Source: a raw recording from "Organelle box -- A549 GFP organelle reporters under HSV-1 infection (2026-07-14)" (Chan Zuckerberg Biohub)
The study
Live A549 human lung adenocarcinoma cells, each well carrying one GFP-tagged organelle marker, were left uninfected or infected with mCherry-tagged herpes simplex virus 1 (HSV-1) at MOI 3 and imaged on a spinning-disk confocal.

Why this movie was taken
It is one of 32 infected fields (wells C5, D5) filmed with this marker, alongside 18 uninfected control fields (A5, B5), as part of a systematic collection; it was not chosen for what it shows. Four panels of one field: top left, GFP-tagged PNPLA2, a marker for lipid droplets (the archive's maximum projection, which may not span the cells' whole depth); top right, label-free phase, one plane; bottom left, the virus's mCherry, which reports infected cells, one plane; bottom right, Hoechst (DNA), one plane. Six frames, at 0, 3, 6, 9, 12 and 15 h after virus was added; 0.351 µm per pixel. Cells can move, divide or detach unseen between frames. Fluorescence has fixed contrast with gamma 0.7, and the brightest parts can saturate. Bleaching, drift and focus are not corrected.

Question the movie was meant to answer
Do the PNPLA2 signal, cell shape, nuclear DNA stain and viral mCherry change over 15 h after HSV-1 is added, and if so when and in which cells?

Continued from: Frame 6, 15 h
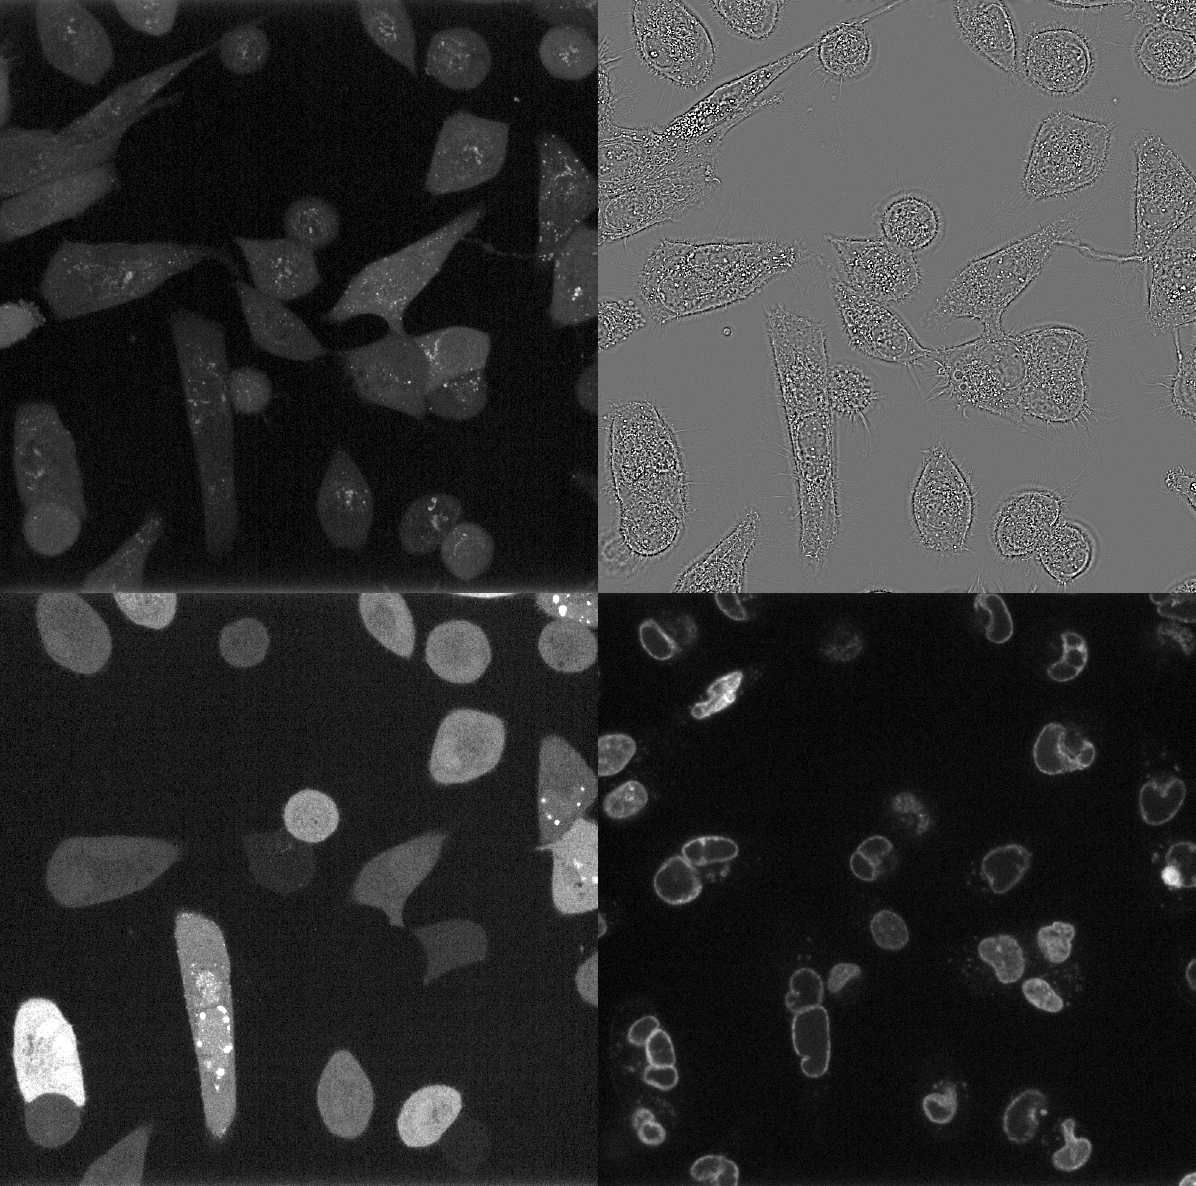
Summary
HSV-1 expresses its genes and replicates in the nucleus while remodelling the host cell; PNPLA2 reports where the lipase sits, on droplets or diffusely. At 0 h the A549 cells were mostly spread, with textured nuclei, scattered PNPLA2 puncta and no mCherry. By 3 h some had contracted, still without visible mCherry. Viral expression appeared in about seven cells at 6 h, then fifteen at 9 h, twenty at 12 h and two dozen at 15 h. From 6 h, chromatin in many infected nuclei was pushed into rims around dark interiors, probably growing replication compartments. Cells went on withdrawing, the covered area falling from about 65% to 37% of the field, although several positive cells partly re-spread by 12–15 h. Scattered PNPLA2 puncta roughly halved in number by 9 h, and several infected cells gathered the remainder into coarse perinuclear clumps or chains, probably clustered droplets. Diffuse PNPLA2 dimmed by some 40%, but it dimmed about as much in uninfected fields, so bleaching or another shared cause suffices. Infection stayed uneven: flat upper-left cells remained mCherry-negative with textured nuclei.

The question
Largely answered. All four readouts change. Shape changes first (3 h), in a subset that includes later positives. Three uninfected fields instead kept spreading (cover 55–69% rising to 82–93%), while two other infected fields shrank like this one, so contraction goes with adding virus. Viral mCherry and chromatin clearing are visible by 6 h and strengthen through 15 h; marginated nuclei are mostly in mCherry-positive cells, but a few begin clearing with only a trace of reporter. Puncta number falls from 3 h in infected fields and stays nearly level in uninfected ones, so the net loss is also infection-associated, though puncta fade in some negative cells and rounding can merge or hide them. Clumping is convincing in the binucleate and re-spread cells, but average punctum size across the field hardly rises. Three-hour gaps limit the ordering. Lipase release and droplet loss cannot be separated: HSV-1-infected astrocytes gained stained droplets by 8 h (PMC8280141), so fewer lipase puncta need not mean less lipid.

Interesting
1. Contraction precedes mCherry and partly reverses. Early viral proteins might loosen adhesion, with later attachment recovering. The sequence is clear in a few cells, and its absence from uninfected fields makes a cause in the virus or its inoculum likely. Test with UV-inactivated virus and imaging every few minutes with actin and adhesion markers.

2. Nuclear clearing and reporter brightness are uncoupled. At 6 h one spindle cell's nucleus, and at 12 h the central-right cell's, are hollowing with barely any mCherry. At 9 h the binucleate cell has nearly empty nuclei but dim mCherry, whereas a brighter lower-right cell keeps more internal chromatin. Replication and tagged-protein accumulation may vary independently, though focus and expression capacity could contribute. I am fairly sure of the mismatch, not its cause. Test by labelling ICP8 and viral DNA alongside mCherry.

3. A thin process joins the right-edge infected cell to the central-right cell, probably drawn out as the touching cells separated between 6 and 9 h. It carries mCherry at 9–12 h; its neighbour is negative at 9 h, a trace positive with a hollowing nucleus at 12 h, and bright at 15 h. This could be cell-to-cell spread, but the neighbour was contracting by 9 h and its nucleus changed within three hours of the process appearing, so slow primary infection seems more likely at MOI 3. Test by low-MOI infection with neutralizing antibody, capsid tracking and severing the process.

